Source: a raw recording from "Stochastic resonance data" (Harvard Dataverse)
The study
The authors use perforated-patch current clamp and calcium imaging on isolated rabbit sinoatrial node (heart pacemaker) cells, injecting sine-wave or noise currents of various amplitudes, to examine the role of stochastic resonance.

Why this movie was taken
It is one of forty recordings; some may be repeat trials on one cell. The listed stimulus is 25 pA white-noise current through the patch pipette at 10-20 s (frames 251-500), with none at 0-10 s (frames 1-250) as the movie's own baseline. For this recording that timing is assumed from the protocol. No drug is listed. Top: calcium indicator fluorescence (dye not recorded), grey, fixed contrast, gamma 0.75. Bottom: same field as smoothed dF/F, black 0 to white 0.35, relative values only; movement or focus shifts also show here. 500 frames, 40 ms each, 20 s, the whole recording; each averages 8 camera frames at an inferred 200 frames/s, binned 2x2, so faster events are blurred. The depositors may also have filtered in time. Pixel size unknown; voltage not shown. Other cells or debris may be in view; straight horizontal steps or fine grids are probably camera artefacts. Brightness is not comparable between movies.

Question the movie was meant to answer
What calcium activity, if any, is seen without injected current and during the noise period, and do the two periods differ?

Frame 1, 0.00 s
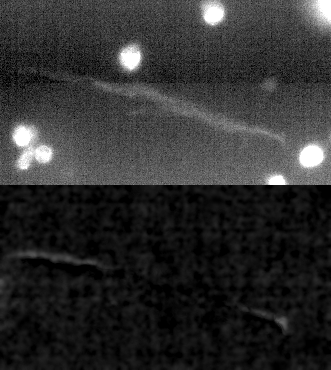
The long, tapering cell crossing the field is probably the isolated rabbit sinoatrial node cell under study, since its slender spindle shape is typical of pacemaker cells. In such cells, other work describes two coupled oscillators. Membrane currents, including the funny current and L- and T-type calcium currents, drive diastolic depolarization, while the sarcoplasmic reticulum, refilled by SERCA, releases calcium locally through ryanodine receptors. The sodium-calcium exchanger turns that release into inward current, helping the membrane reach threshold, and the action potential then triggers a cell-wide calcium transient. Some isolated cells never fire, showing only local releases or none. The experiment asks whether 25 pA of noise, expected from 10 s, can lift such weak signals over threshold, which is stochastic resonance.

At the start, without injected current, the cell's calcium appears low: its body is only faintly fluorescent, and dF/F along its middle matches background. The thin ends do show signal, but a dark band runs alongside the bright one, so they have probably shifted position rather than released calcium. The very bright round bodies are probably rounded, dying cells or debris holding much dye. One frame cannot distinguish a dormant cell from a beating one caught between transients.

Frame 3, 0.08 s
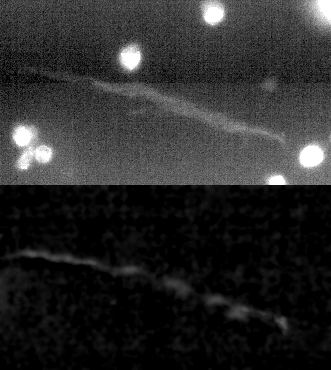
The cell is now releasing calcium on its own, before any noise current is due. At 0.04 s its middle was still at background, but by 0.08 s about four separate patches along the body have risen in dF/F, modestly, with dimmer gaps between them. They brighten within one 40 ms frame, too fast for a single calcium wave creeping from one end. This near-synchrony suggests a common trigger, probably an action potential just beginning: L-type calcium entry would open ryanodine receptors, and the best-coupled or best-loaded release sites would respond first. Alternatively, several local releases have coincided late in diastole and may be helping drive the membrane to threshold through sodium-calcium exchange. If the patches merge into a cell-wide rise, the first reading gains support; if they fade separately, the second does.

The thin ends were already bright beforehand, with the dark flank persisting along one of them, so displacement still best explains their signal.

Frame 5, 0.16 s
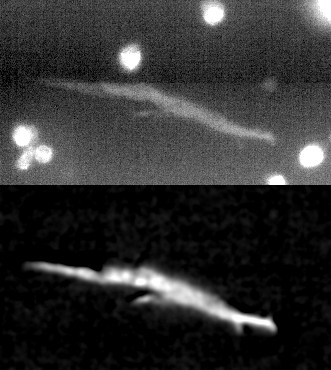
The cell has fired a spontaneous beat, with the calcium rise followed by contraction. By 0.12 s the separate patches had merged into a nearly uniform rise along the whole body. This favours an action potential opening L-type channels and recruiting ryanodine receptors almost everywhere at once, since a wave would be expected to show a travelling front. The patches may have been its first release sites or late-diastolic local releases; 40 ms frames cannot separate these.

At 0.12 s the cell had hardly changed length, but by 0.16 s both tips have drawn inward and the body has thickened and bent. Calcium has probably bound troponin and started cross-bridge cycling in this cell's myofibrils, which are usually sparse in pacemaker cells. The round bodies stay put, so the cell itself is moving. The brighter ends and beads at 0.16 s therefore partly reflect displacement and thickening, leaving the true calcium peak uncertain. No noise current is due yet, so this cell is not dormant.

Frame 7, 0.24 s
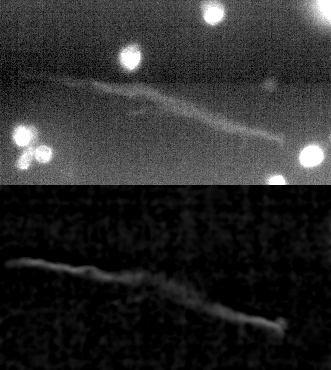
The cell is now clearing calcium and relaxing after its spontaneous beat. dF/F falls by roughly half along the body by 0.20 s and is only weak by 0.24 s, dimming nearly everywhere together rather than retreating as a front. That suits removal distributed along the cell: probably SERCA pumping calcium back into the sarcoplasmic reticulum while sodium-calcium exchange extrudes the rest, its inward current helping the next diastolic depolarization. The movie cannot apportion the two.

Mechanical recovery seems to lag. At 0.20 s the body is still thick and bent although calcium is already well down; by 0.24 s the tips have moved outward and the body has thinned and straightened, probably as calcium leaves troponin and cross-bridges detach. Thinning itself lowers fluorescence, so the true calcium decay may be slower than it looks. The ends stay brighter than the middle, through incomplete return to position, slower local clearance, or both.

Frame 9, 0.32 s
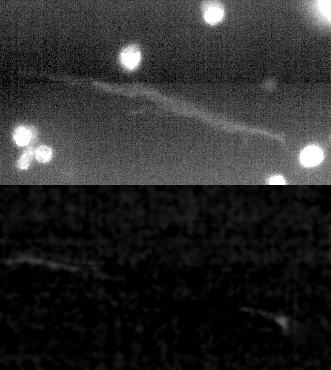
The cell has finished removing the calcium from its first beat and is back in a diastolic state. Most of the remaining signal along the body is lost between 0.24 and 0.28 s, and by 0.32 s the middle matches background, so the visible transient lasted roughly 0.2 s from its first patches. The cell also finishes re-lengthening, its body thin and nearly straight again, as expected once calcium leaves troponin.

Only the thin ends keep signal, as narrow streaks much like those seen before the beat. That recurrence favours extension of the tips into new positions over slow calcium clearance there, although local calcium cannot be excluded.

No local release rises clearly above the flicker along the body, but small or brief releases could be lost in the averaging. Unseen here, SERCA is probably still reloading the sarcoplasmic reticulum while funny current and sodium-calcium exchange begin depolarizing the membrane toward another beat.

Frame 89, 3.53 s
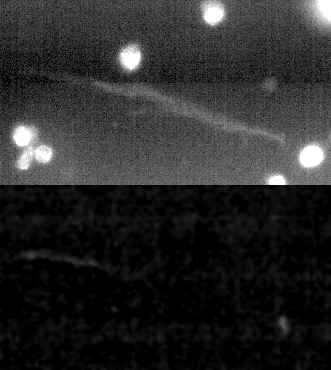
The cell keeps beating by itself without injected current, completing ten more beats since 0.32 s, about three per second. By 3.53 s its body is again long, thin and at background in dF/F, so calcium clearance and relaxation keep pace, with no visible build-up of resting calcium.

Local release ahead of the beat now shows clearly. At 1.96 s a patch rises in the half of the body nearer the shorter tip; by 2.00 s it is larger and brighter while most of the middle is still near background; calcium rises cell-wide only at 2.04 s. An action potential would be expected to open L-type channels along the whole cell within one frame, so a patch leading by about 80 ms is more probably late-diastolic ryanodine-receptor release. Its calcium could drive sodium-calcium exchange and hasten threshold, and this beat does end the shortest interval so far, about 0.30 s; in other rabbit pacemaker cells, earlier and better synchronized local release accompanies shorter cycles (PMC3695077). Voltage would be needed to prove the order here.

The same half leads again, more faintly, at 3.29 s, before the cell-wide rise at 3.33 s and the strong, shortened state at 3.37 s. The brightest tip signal coincides with shortening, so displacement probably contributes.

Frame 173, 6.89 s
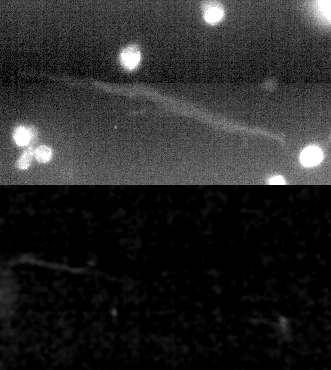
The cell is still pacing itself without injected current, at about three beats per second, and by 6.89 s the body is again thin, extended and at background in dF/F. Calcium removal evidently still balances entry and release, with no visible diastolic build-up.

The half nearer the shorter tip repeatedly releases calcium first. At 4.01 s a strong patch there, with a weaker one at the shoulder toward the longer tip, precedes the cell-wide rise at 4.05 s. Another appears at 6.29 s and has enlarged by 6.33 s, with the middle still at background, before release becomes cell-wide at 6.37 s. This recurrence makes a favoured site likely, where ryanodine receptors may be better coupled or loaded. The last beat has only two very faint patches in these regions at 6.65 s, close to flicker, before the cell-wide rise at 6.69 s, so the size of the early release varies from beat to beat.

Calcium in the middle is near maximal by 6.73 s, while the tips draw in further by 6.77 s, consistent with force lagging calcium. A short spur and a streak beside the body also brighten, probably fine processes carried by contraction, though calcium may contribute.

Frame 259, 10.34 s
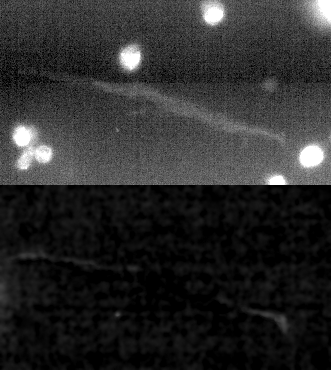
The cell enters the assumed noise period still beating in the same way, with no visible immediate response to the injected current. A small patch in the half nearer the shorter tip already brightens at 9.98 s, in the last baseline frame, and is larger at 10.02 s, with a fainter one at the shoulder toward the longer tip. Calcium then rises along the whole body by 10.06 s and is strongest, with the cell shortened, at 10.10 s. It falls steeply by 10.18 s and reaches background in the middle by 10.22 s, so release, contraction and clearance keep their baseline order and pace.

Because local release began before the current was due, and this beat follows the previous one by about 0.33 s, the usual interval, the noise probably did not trigger it. The leading half is again the one that led at baseline, probably because its ryanodine receptors are well coupled or well loaded.

By 10.34 s the cell is long and thin, with hints of signal near both early-release regions that barely exceed flicker. One cycle cannot show whether noise changes the rate.

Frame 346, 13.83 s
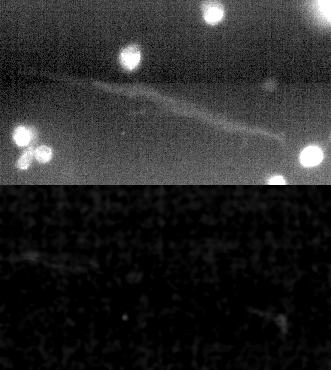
The cell keeps pacing itself about 3.6 s into the assumed noise period, with the same sequence of release, contraction and clearance as at baseline. Its shortest intervals of this stretch, about 0.30 and 0.31 s, end near 12.3 and 12.7 s. Before the second, local release is again visible two frames ahead: a patch in the half nearer the shorter tip at 12.59 s, strong at 12.63 s with the middle still at background, then a cell-wide rise at 12.67 s. An equally short interval occurred without current near 2.0 s, so this is within the cell's own variability.

At 13.63 s a compact patch rises in the same half, with only a trace at the opposite shoulder that displacement could explain. Release is cell-wide by 13.67 s and strongest, with shortening, at 13.71 s, and the body is back at background by 13.83 s.

Early release in this half, seen both before and during noise, makes an intrinsically favoured site more likely. Injected current should spread almost evenly through so small a cell, so it probably does not choose the site, though it could shift the timing.

The tip streaks are brighter in late diastole than at 13.83 s, just after clearance, which further favours tip re-extension over calcium.

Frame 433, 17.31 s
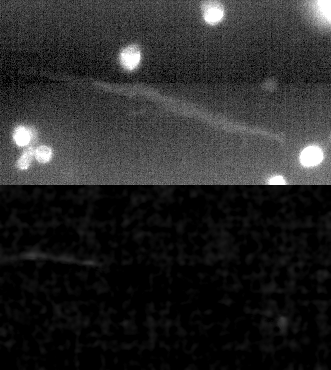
The cell is still beating about 7.3 s into the assumed noise period, and its calcium cycle keeps the baseline form. At 16.99 s release again leads in the half nearer the shorter tip, now with a streak running toward that tip and only a trace at the opposite shoulder. Calcium is up along the whole cell by 17.03 s, strongest with shortening at 17.07 s, and back to background in the body by 17.19 s, so SERCA and exchanger clearance probably keep their pace.

The early patch has a brighter rim around a dimmer core. Release just under the membrane, where the exchanger could convert it to depolarizing current, might look like this, but so might calcium skirting a nucleus; the detail is near the limit of these smoothed frames.

No new release shows by 17.31 s, so this beat-to-beat interval exceeds 0.32 s, still compatible with about three beats per second. A cell already pacing itself leaves little subthreshold signal for noise to rescue.

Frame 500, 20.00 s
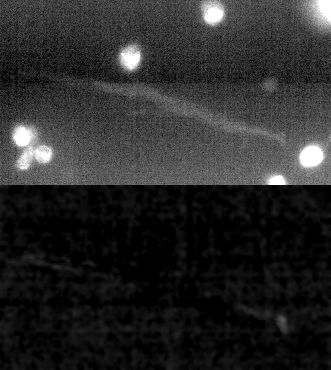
The cell ends the recording still pacing itself, completing another beat almost 10 s into the assumed noise period and returning to diastole. Local release can still run well ahead of the beat: a patch in the half nearer the shorter tip is present at 18.32 s, spreads within that half at 18.36 s, and is followed by a cell-wide rise at 18.40 s. In the last beat release again leads there at 19.68 s, with a streak toward that tip and no clear patch at the opposite shoulder. Calcium then rises cell-wide by 19.72 s, is strong with shortening at 19.76-19.80 s, and reaches background along most of the body by 19.88-19.92 s. One favoured site, probably rich in well-coupled or well-loaded ryanodine receptors, thus recurs in both periods.

A faint streak toward the shorter tip lingers to 20.00 s, probably from incomplete re-extension, though weak local release is possible.

The rate remains about three beats per second, with intervals near 0.33 s as at baseline. The cell has cleared its calcium between beats throughout, so neither failure of pacing nor calcium overload accompanies the noise.

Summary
This isolated, probably rabbit sinoatrial node cell paces itself throughout, and each beat couples calcium release to contraction. It produces 60 cell-wide transients in 20 s, one every 0.33 s on average (range about 0.30-0.36 s).

In most beats a patch appears first in the half of the body nearer the shorter tip. Usually it leads by one 40 ms frame, but before the beats at 2.04, 6.37, 10.06, 12.67 and 18.40 s it is visible about 80 ms ahead, with the middle still near background. That lead favours late-diastolic ryanodine-receptor release over the action potential's own first release. Calcium then rises along the whole body within about 40 ms, probably as an action potential opens L-type channels and recruits ryanodine receptors nearly everywhere. The cell shortens and thickens, with relaxation lagging the fall in calcium, and the body clears to background about 0.2 s after the first patches.

From other work, SERCA probably refills the store while the sodium-calcium exchanger removes calcium and, with funny current, helps depolarize the membrane again. None of these steps, nor voltage, is directly visible. Diastolic calcium in the body returns to background between beats, without visible build-up.

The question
The movie answers this partly. Without injected current (0-10 s) the cell makes 30 regular whole-cell transients, most with early local release; during the assumed noise period (10-20 s) it makes 30 more. The mean interval is 0.33 s in both halves, and beat-to-beat spread is also alike (standard deviation about 0.014 and 0.012 s). Early release clearly leads in the same region in 18 of 30 baseline beats and 21 of 30 noise beats, a small difference. There is no onset response or pause; the patch leading the first noise-period beat was already present at 9.98 s. Transients are about 8% smaller in the second half, but they were already declining during baseline and do not step down at 10 s. Dye loss, bleaching, focus or a slow fall in release could explain this, so it is not evidence for a noise effect.

Thus any effect on rate or regularity is too small to see here. Rescue of a silent cell could not be tested, because this one already fires. In another cell of the same dataset, 50 pA noise was accompanied by a clear rise in interval spread, so calcium timing can reveal such a change. Small effects here remain possible, given 40 ms frames, contraction artefacts, assumed stimulus timing and no voltage record.

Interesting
1. Early release favours one region, both before and during noise. Ryanodine receptors there may be larger, better coupled or better loaded clusters; in models of rabbit pacemaker cells, larger clusters act as hubs that recruit smaller ones (PMC11592670). I am confident in the site but not its cause. Fast confocal imaging with voltage could show whether release precedes the action potential; ryanodine receptor and L-type channel immunostaining could test coupling.

2. Larger early release tends to end shorter intervals, weakly (rank correlation about -0.33 over 59 intervals), as when strong patches precede the beats at 2.04 and 12.67 s. This fits other work linking earlier, synchronized local release to short cycles (PMC3695077), but frame timing could bias it. Confidence is low; faster imaging with voltage, before and after ryanodine, would test it.

3. The shoulder toward the longer tip also releases early in a minority of beats, in both halves (about 8 and 11 of 30), so noise need not explain it. It is clear at 4.01 and 10.02 s and trace or absent at 16.99 and 19.68 s. This site may recover or reach its release threshold less reliably. Confidence is low, because the tip moves nearby; imaging with contraction blocked would help.

